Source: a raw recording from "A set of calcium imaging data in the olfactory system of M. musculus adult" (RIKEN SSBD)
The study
In vivo two-photon GCaMP imaging of sensory neurons, their axon terminals in glomeruli, and mitral/tufted cells, comparing activity under different nasal airflow conditions and odor dilutions.

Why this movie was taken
It is one of many recordings in the collection, not chosen for what it shows. It images the olfactory bulb of a living mouse; the signal is inferred to be from mitral/tufted cell dendrites in glomeruli. The GCaMP variant is not recorded. Labels imply valeraldehyde at 1:1000 and periodic airflow, one artificial sniff per 0.6 s; a companion movie uses continuous airflow. Both panels show the same 509 x 24 µm strip. Top: gray fluorescence, lightly smoothed. Bottom: dF/F against the 41-46 s mean, blurred by 4 µm (black no change, red +30%, yellow +80%, white +150% or more, blue -25%, cyan -50%). Detector offset was not subtracted, and motion and bleaching were not corrected. The 188 frames are 0.106 s apart, each the mean of 3 scans, covering 41.0-60.8 s of a 315 s recording. Stimulus times were not recorded; the first of six odor presentations is inferred to start at about 48 s, from sampled trials of the series. No breathing trace is available.

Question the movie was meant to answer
Does fluorescence along the strip change around the inferred odor time or with the sniff cycle, and if so where, when and in which direction?

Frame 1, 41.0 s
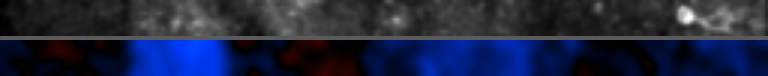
In the olfactory bulb, sensory neurons expressing the same odorant receptor send their axons to shared glomeruli. There they release glutamate onto the apical tufts of mitral and tufted cells, while periglomerular and short-axon cells shape that drive. The strip crosses several glomeruli, and GCaMP, inferred to be in mitral/tufted dendrites, reports their calcium, a slow proxy for synaptic input and spiking. In other work, sniffing paces these cells even without added odor, because airflow delivers ambient odorants and mechanically stimulates sensory neurons [PMC8007577]. The experiment asks whether artificial sniffs every 0.6 s pace each glomerulus, and how valeraldehyde, expected near 48 s, changes that.

Before odor, the glomeruli are already in different states. One sharply bounded domain about 65 µm wide, a plausible glomerular width, sits a little over 20% below its own 41–46 s mean, though its resting fluorescence is fairly high. A broader domain farther along is more mildly low, and the tissue between them is near its mean or slightly above. Tufts sharing one input probably dip together, perhaps in a trough between sniffs, but one frame cannot show rhythm. The compact bright body with looping processes near the far end is probably a tufted or juxtaglomerular cell; its brightness may reflect expression rather than activity.

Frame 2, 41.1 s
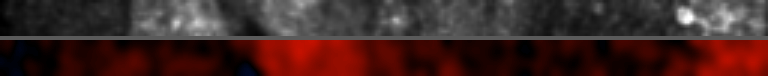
Several glomeruli gain calcium together within about 0.1 s, well before the inferred odor, so the tufts probably received a shared burst of input. The domain that was over 20% below its mean returns to slightly above it, and the broader low domain also recovers. The neighbouring domain, earlier near its mean, climbs to roughly 20% above it, as does the tissue around the looping processes at the far end. Glomeruli thus differ in both starting level and peak, as they would if their sensory inputs differ in strength or timing.

A sniff-driven volley of sensory neuron glutamate is a good candidate, and the jump is fast enough for GCaMP onset, but one rise does not establish a 0.6 s rhythm. The dark gap between the first two domains rises only a few percent, and one edge of it dips. That is weak evidence against a uniform brightness change, because an uncorrected detector offset mutes changes in dim tissue; a small tissue shift in depth could still contribute.

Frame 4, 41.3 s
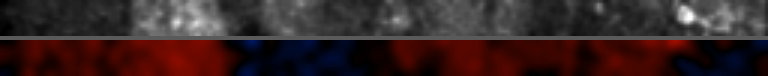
The glomeruli are peaking in sequence rather than together. The second domain and the looping processes at the far end, already high at 41.1 s, fall within about 0.2 s to just below their means. Meanwhile, the compact first domain climbs to roughly 20% above its mean at 41.2 s and is still clearly raised at 41.3 s. The broader domain also peaks near 41.2 s, at about 15%, and declines later than the second. The different levels at 41.0 s therefore look more like different phases of one fluctuation than fixed differences in state.

Glomeruli are known to differ in their timing within a sniff, through receptor sensitivity, airflow reaching different parts of the epithelium, and local inhibition, so a lag of about 0.1 s is plausible. The fast fall probably needs input to stop, perhaps helped by periglomerular inhibition, and is quick for GCaMP decay, so tissue motion may contribute. Opposite changes in neighbouring domains argue against a global brightness change, but less than one 0.6 s cycle has been seen.

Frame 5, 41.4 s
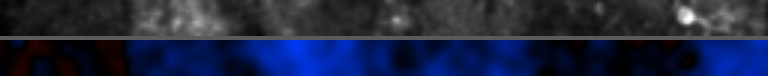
Calcium is now falling in nearly all the glomeruli, and the order of the decline follows the order of the peaks. The second domain, which peaked first, is deepest, about 17% below its mean. The looping processes at the far end are at roughly −15%. The compact first domain, which peaked later, drops from clearly raised to mildly low, as does the broader domain, while tissue before the first domain stays near its mean. If input has paused between sniffs, tufts would clear calcium by extrusion and buffering, with the earliest-driven glomeruli furthest along; periglomerular inhibition may help.

At 41.0 s the first domain was low and the second near its mean, so the second seems to lead by about one frame, 0.1 s or slightly less. A 0.6 s rhythm would put the first domain's next trough near 41.5–41.6 s. However, such a broad, steep drop within 0.1 s is fast for GCaMP decay and weakens the earlier case against a shared brightness change: a brief focus shift could add to it.

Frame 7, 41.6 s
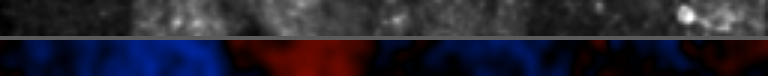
The glomeruli reach a shared trough and then start a new rise in staggered order. At 41.5 s the first, second and broader domains and the looping processes all sit roughly 20–25% below their means. By 41.6 s the second domain has jumped to about 10% above its mean and the looping processes to slightly above theirs, while the first domain has only begun to recover and the broader one is still slightly low.

This closely repeats the pattern at 41.0 s, one sniff period earlier, with the second domain again ahead of the first. The simplest reading is that a new sniff has delivered sensory glutamate to the earlier-responding tufts first. The negative values then mark lulls between volleys, since the reference is a mean across cycles, and need not mean inhibition.

The compact bright body changes much less than its neighbouring processes, which weakens the focus-shift explanation, though cycle-locked motion could also repeat. One recurrence suggests a 0.6 s rhythm but does not prove it.

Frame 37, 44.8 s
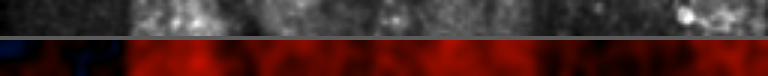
The glomeruli are being paced by the sniff cycle before the odor is expected: about five 0.6 s periods after 41.6 s, they still follow the same rhythm in the same order. The second domain and looping processes are already falling at 44.3 s while the first domain stays high. All reach low values by 44.5 s, and by 44.6 s the second domain is back at its mean while the first is still about 20% below. By 44.8 s the first and broader domains have risen to roughly 17% above theirs.

The second domain's lead, just under 0.1 s, therefore persists, and swings stay near ±20%, with no clear adaptation. Each artificial sniff probably triggers sensory glutamate release through airflow or ambient odorants, with receptor sensitivity or local inhibition setting each glomerulus's delay. The steadier compact body and the different phases make a one-off focus shift unlikely, though cycle-locked motion could still add to the swings.

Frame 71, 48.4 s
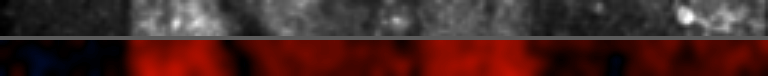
Ambient, sniff-paced drive still dominates these glomeruli, and valeraldehyde has not visibly changed it by 48.4 s, just after its inferred onset. Six sniff periods after 44.8 s, the tufts are in nearly the same state, with the first and broader domains again roughly 18% above their means. The second domain still leads: it reaches its mean at 48.2 s while the first remains about 20% low, then rises to about 17% above at 48.3 s and is falling as the first peaks.

The 48.1 s lull, about 20–25% below the mean in several domains, is no deeper than earlier ones, and peaks are no higher. The stable lag suggests that each glomerulus's sensory timing and local inhibition are unchanged. Odor may not yet have reached the epithelium, the inferred onset may be off, or these glomeruli may respond weakly. Recurring lows at each sniff phase cannot count as odor-evoked suppression.

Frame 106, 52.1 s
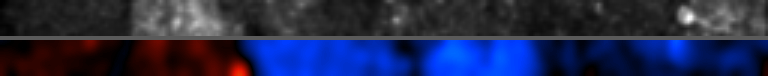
A strong odor-like response has swept through many of these glomeruli, and some are now left with too little calcium. From about 49.3 s, calcium climbs in the broader domain and in the tissue and thin process beside the compact body. About 0.1 s later, a domain some 75 µm wide before the first domain, almost silent until now, shoots up to at least +150%. The process exceeds +130%, the broader domain reaches about +80% and the looping processes about +55%; the second domain gains only about +35%. Sensory glutamate driven by valeraldehyde is the likely cause. Two crests about 0.6 s apart suggest that successive sniffs carried it in, though pulsed delivery could do the same.

The first domain is not recruited: its sniff peaks halve to about +10% while its troughs stay near −25%, so odor may suppress it. The gap beside it rises later, peaking near +65% at 50.5 s and fading slowly; one spot there is still about 35% raised.

After about 50.5 s the broader domain falls to −40 to −44%, losing its sniff swing, and is only beginning to recover at 52.0 s. The second drops to about −38%. Periglomerular or short-axon inhibition could do this, but reduced sensory glutamate is at least as plausible, since it accompanied nearly all calcium suppression in one imaging study [PMC8059884]. Without stimulus times, the odor link is inferred.

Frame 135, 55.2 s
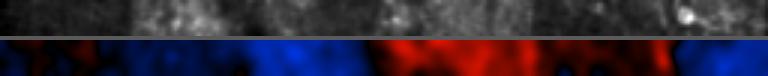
The broader domain has passed from suppression to sustained excess calcium, as a rebound or lingering odor drive would produce. Its sniff peaks regrow cycle by cycle, from about −16% at 52.0 s to +30% at 52.7 s, +52% at 53.2 s and +59% at 55.0 s, about three times the pre-odor peak. By 54.1–54.8 s it stays at or slightly above its mean even in the lull. Sniffs still pace it, so the whole cycle has shifted upward and the swing has grown by about half.

The second domain, still about 33% low at 52.2 s, has recovered by about 53.7 s to its pre-odor range, near −25 to +20%, and still peaks about 0.1 s before the first, which swings as before. Recovery argues against bleaching as the cause of the earlier loss.

Relief from inhibition, with sensory terminals or tufts briefly more responsive, could explain the overshoot; delayed excitation by lingering valeraldehyde is an alternative. Odor offset is unrecorded. The thin process beside the compact body, strongly driven in the burst, joins the excess, following the sniffs up to about +48%. So does tissue at the near edge of the broader domain, while the domain before the first has returned to its mean. The after-effect is therefore selective, and not simply largest where the burst was largest.

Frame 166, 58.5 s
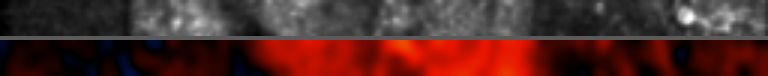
The broader domain still holds an excess of calcium more than three seconds later, though the excess may be starting to fade. It peaks near +47% at 58.0 s and falls to about its mean, or slightly below, at 58.3–58.4 s; at 55 s it reached about +59%. Compared with the pre-odor cycle, its mean is over 20% higher and its swing about 40% larger. Slow residual calcium or tonic depolarization would explain the upward shift, from either rebound or lingering valeraldehyde, while the larger swing suggests that each sniff also evokes somewhat more calcium. A patch at its near edge remains raised through the lull.

The first and second domains keep roughly their pre-odor range, and the second still reaches peak and trough about 0.1 s ahead, so receptor-specific timing survived.

The thin process beside the compact body nearly fades in each lull and reappears within the same sniff. Its own sniff-paced calcium is the simplest reading, since the neighbouring body hardly follows, though cycle-locked motion may contribute.

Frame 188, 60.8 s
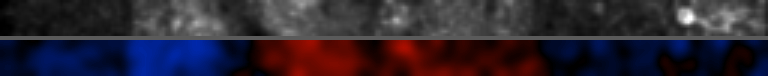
The broader domain is relaxing toward its pre-odor rhythm, as slow residual calcium or tonic depolarization would if it were decaying. Its peak is about +39% at 60.4 s, down from +59% near 55 s, and its lull now dips to about −10% at 60.7 s, though neither has reached the pre-odor level near ±20%. Peak and lull have dropped together while the swing shrinks only slightly, so sniff-driven input probably persists as a slower offset fades.

The second domain still peaks near +22% at 60.3 s, 0.1 s before the first, and recovers earlier after the lull. The first reaches only about +13%, and the domain before it, so strongly driven in the burst, stays slightly low throughout; weaker ambient drive, bleaching or a small depth shift could explain this.

Overall, sniffs pace most of these glomeruli throughout. Probable odor effects differ among them: the burst was strongest in the domain before the first and in the thin process, whereas deep suppression followed by lasting excess is clearest in the broader domain. With one presentation and no stimulus times, that link remains inferred.

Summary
Each glomerulus pools one receptor type's input onto mitral/tufted tufts, while local inhibitory cells limit that drive. From 41 s, calcium in most of these tufts rises and falls every 0.60 s, by roughly ±20%, probably because each artificial sniff triggers sensory glutamate release through airflow or ambient odorants. The second domain leads the first by about 0.08 s; the broader domain falls between.

From about 49.3 s a burst spreads across much of the strip. The domain before the first, hardly sniff-paced until then, exceeds +150%; the thin process near the compact body exceeds +130%, the broader domain reaches about +80%, the looping processes +55% and the second domain +35%. The first domain instead loses half its sniff peaks. The gap beside it peaks later, at 50.5 s. The broader domain then falls to −40 to −44% until about 51.8 s and the second to −38%. The broader domain's sniff peaks return at about 52.7 s and reach +59% at 55.0 s, fading to about +39% by 60.4 s, while the second regains its range by about 53.7 s. Valeraldehyde probably drove the burst; inhibition or reduced sensory release could cause the dip, and rebound or lingering odor the excess.

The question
Largely answered, with the odor link inferred. Sniff cycle: several glomeruli rise and fall once per sniff with stable phase differences (41.0–48.7 s, and again from about 53 s). In the companion movie of apparently the same field under continuous airflow, this rhythm is almost absent (under about 3%), so it depends on the sniff pulses; small pulse-linked depth shifts cannot be excluded.

Odor time: fluorescence rises from 49.3–49.4 s in all domains except the first, which dips; it falls below the mean in the broader domain from about 50.5 s and in the second from about 50.9 s, and stays elevated in the broader domain from about 52.7 s. The companion shows a similar burst, dip and later excess in the broader domain, which favors an odor effect that does not require sniff pulses. Stimulus times are missing, each movie covers one presentation, and motion and bleaching are uncorrected.

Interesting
1. Excitation, suppression and prolonged excess occur in one domain, whereas the most strongly driven domain simply returns to its mean. Inhibition may overshoot and then release, but suppressed mitral/tufted calcium was nearly always accompanied by reduced glutamate in other work [PMC8059884], so sensory adaptation or presynaptic inhibition is a strong alternative. The sequence is clear; the mechanism is uncertain. Test by averaging all six presentations, imaging glutamate alongside calcium, and blocking GABA receptors locally.

2. The sniff rhythm nearly vanishes in the broader domain during the deepest suppression, about 51.1–51.8 s, while the first domain and looping processes keep swinging. It does not vanish during the burst, which has two crests about 0.6 s apart; the companion burst has them too, so the odor itself may be pulsed. Sensory release may be depressed, or calcium may sit near the indicator's floor. Fairly sure of the loss. Test with glutamate and voltage indicators.

3. The first domain's sniff peaks halve during the burst while its neighbours are excited, and it also dips in the companion. Lateral inhibition or odor suppression of its own sensory neurons would fit. Moderately sure of the effect. Test with sensory-terminal imaging.

4. The second domain's lead persists before and after the response, suggesting that receptor sensitivity or airflow route sets timing separately from response strength. Sure of the order; the lag is less than one frame and comes from fitting many cycles. Test with faster scanning, varied airflow and a calcium-insensitive label.

